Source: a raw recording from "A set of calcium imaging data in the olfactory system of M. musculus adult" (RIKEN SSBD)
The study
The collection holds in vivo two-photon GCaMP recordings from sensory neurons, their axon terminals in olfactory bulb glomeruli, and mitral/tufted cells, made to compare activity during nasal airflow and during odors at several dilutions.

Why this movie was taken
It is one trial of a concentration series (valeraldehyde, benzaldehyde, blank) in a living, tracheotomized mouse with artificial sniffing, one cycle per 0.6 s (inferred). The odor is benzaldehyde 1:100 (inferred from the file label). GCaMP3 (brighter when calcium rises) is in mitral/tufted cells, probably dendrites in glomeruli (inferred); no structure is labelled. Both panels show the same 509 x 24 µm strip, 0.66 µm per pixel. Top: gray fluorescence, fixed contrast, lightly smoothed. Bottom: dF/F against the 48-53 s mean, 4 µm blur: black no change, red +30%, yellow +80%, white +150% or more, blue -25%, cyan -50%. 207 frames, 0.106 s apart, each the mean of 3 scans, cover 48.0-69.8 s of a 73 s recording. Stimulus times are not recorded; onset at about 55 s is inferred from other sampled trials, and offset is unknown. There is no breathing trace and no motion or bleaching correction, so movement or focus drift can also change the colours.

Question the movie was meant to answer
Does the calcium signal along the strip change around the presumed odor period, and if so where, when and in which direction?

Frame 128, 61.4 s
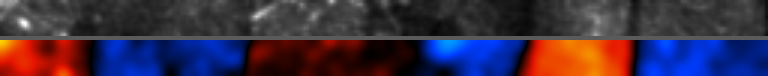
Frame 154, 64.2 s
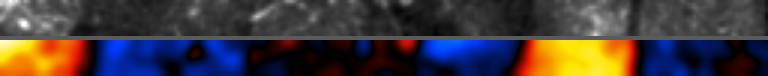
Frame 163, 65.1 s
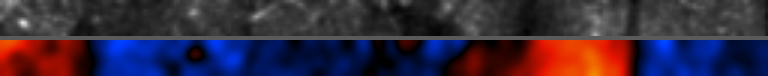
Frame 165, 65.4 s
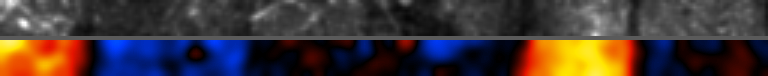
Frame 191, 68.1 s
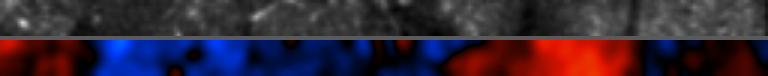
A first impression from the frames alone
Active regions jump about 0.25 s earlier in the sniff as the odor probably ends, but the suppressed region returns at its old phase. Measured in notes: two shortened intervals near 61.3-61.8 s leave the active regions pulsing about 0.25 s earlier, while the farther part returns near its pre-odor phase, so neighbours alternate on each sniff (e.g. 68.1/68.3, 68.6/69.0, 69.3/69.5 s). Established: falling concentration usually lengthens response latency, so an advance while odor declines is the opposite of that expectation. Inference: odor stored in the nose or tubing may arrive at another airflow stage, airflow and odor may drive opposite sniff phases, or circuit timing may change. The jump is abrupt, not gradual, which favours a switch in delivery.

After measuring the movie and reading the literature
After strong odor, smell-map pulses flip sniff phase
In one mouse, after one strong benzaldehyde trial probably ended, five of six measured parts of its smell map pulsed half a sniff cycle out of step with their earlier airflow rhythm while the sixth returned near its old timing, perhaps because leftover odor arrives on the other half of the airflow cycle.

Two limits come first. No pump, airflow or odor trace exists, so cause and odor end are inferred; and there is one trial per dilution in one mouse.

Mitral/tufted cell signals in this strip pulse once per artificial sniff, about every 0.6 s, even before odor. That airflow rhythm gives each trial a clock. The claim was that active regions move earlier when odor probably ends, while a suppressed neighbour returns at its old phase.

The pixels support the change of phase. At benzaldehyde 1:100, 29 of 36 measurable column blocks end more than 0.2 s from their own pre-odor phase, near half a cycle; the five that stay lie together in the region just past mid-strip, which returns within about 0.06 s. The change between neighbours takes about two 5-micrometre blocks and can be seen by eye. It is the same in both halves of the strip and with display gamma removed; splices, saturation and the three-scan averaging do not explain opposite phases side by side.

Calling it an advance is not warranted. Phase is known only modulo one cycle. At the switch, pulses shrink to about half in the two strongest regions and the third region misses a beat. A simulated handover between two drives gives that dip; a steady drive arriving earlier does not.

The flip follows concentration: partial at 1:900 (9 of 24 blocks, all in one region, plus a brief weak flip in another), none in 111 blocks of the 1:8100, valeraldehyde 1:2700 and blank trials. It also follows sensitivity: the two regions strongly driven at 1:8100 are the two that go antiphase at 1:900, against none of three less sensitive ones. This is a small, after-the-fact test.

The simplest reading, inferred, is that strong odor lingers in nose or tubing and reaches the epithelium on the half-cycle when clean air is not entering. Clean inhalations washing away tonic odor, proposed elsewhere (PMC6597857), fit less well: pulses rise in 0.37-0.42 of a cycle, as simulated pulses do, while simulated dips give 0.56-0.62.

Some measurements go against plain clearance. The far end's antiphase pulses grow over seven seconds, another region's stay constant, and the most sensitive region barely pulses at 1:100. Recovery from inhibition or saturation must be added, and inverted post-odor circuit activity is a live alternative. Inward-only sniffing would also forbid retronasal reflux.

The record has no methods and the likely source paper was not readable. No paper found shows a within-trial half-cycle change at odor end. The signal is real; its likeliest cause is odor delivery and clearance, which makes it mainly a warning for phase analyses that include the seconds after strong odor.

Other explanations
1. Circuit change: inhale-phase inhibition with late or rebound firing after odor. For: E's antiphase rhythm grows while its mean is below baseline; B at 1:900 flips with its mean near or below baseline; inverted post-odor responses are known. Against: several regions take nearly the same new phase; fast onset in L and D within about one cycle; order follows sensitivity. About 18%.
2. Clean-air wash-out of tonic retained odor. For: L and D stay tonically high (dF/F 0.82, 1.30), and PMC6597857 proposes such wash-out. Against: measured rise fractions 0.37-0.42 match simulated pulses, not dips (0.56-0.62), for decay constants 0.15-0.6 s; the simulation is simple. About 10%.
3. Pump reset in this trial. For: S is silent across the switch, so the clock was not followed continuously. Against: S returns 0.04-0.06 s from its old phase, not 0.3 s; Bz 1:900 shows both phases in one trial; 0 of 111 control blocks shift. About 4%.
4. Movement, focus, splice, display or averaging. Against: opposite phases side by side; same result in top and bottom halves and either gamma; under 0.01% saturated pixels after odor; no repeated frames. About 1%.
5. True latency advance of the same drive (reader's wording). Against: amplitude dip, C misses a beat, direction undecidable modulo a cycle. About 2%.

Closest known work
Nearest: PMC6597857 (passages opened): artificial inhalation, mitral/tufted GCaMP imaging; suggests clean inhalation removes nasal odor components and so suppresses activity. Same: airflow of clean air acting opposite to odor inhalation. Differs: single inhalations at 0.25 Hz, no change of phase at odor end. Left as new: the within-trial half-cycle change after strong odor beside an unflipped region, and its dependence on concentration.
PMC13066794 (passages opened): inverted OFF population responses in mouse bulb; no sniff phase in the passages read.
PMC9008203 (passages opened): review; orthonasal input in inhalation, retronasal in exhalation; no switch at odor end.
PMC3626767 (passages opened): retronasal glomerular maps; suggests exhalation timing could mark them; not measured.
PMC4208450 (passages opened): exhaled odor may contribute retronasally, but not with inward-only artificial sniffing.
PMC4326425 (passages opened): retronasal olfaction in mice; nothing on phase found.
PMC6397952 (passages opened): responses to concentration steps by spike count; no phase flip in passages read.
PMC3027679 (passages opened): two-way simulated nasal flow in rat; no post-odor flip in passages read.

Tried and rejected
Common clock change: rejected; median shifts 0.007-0.017 s in three control movies. Joint pre/post period fits gave 0.598-0.600 s in 7 of 8 control-movie regions; Bz 1:900 region B gave no minimum, as expected of a flip. Short-window period fits were too noisy in weak regions, so fixed-period phase was used. Splice: rejected. Gamma, saturation and strip half: no effect on the flip. Constant-amplitude advance or delay: the advance lacks the dip and the delay has the wrong intermediate phases. Wash-out dip versus pulse: simulated and disfavoured. An earlier statement that antiphase pulses are ten times the airflow rhythm was corrected: about 5-8 times in L and D. The first script failed for lack of a module.

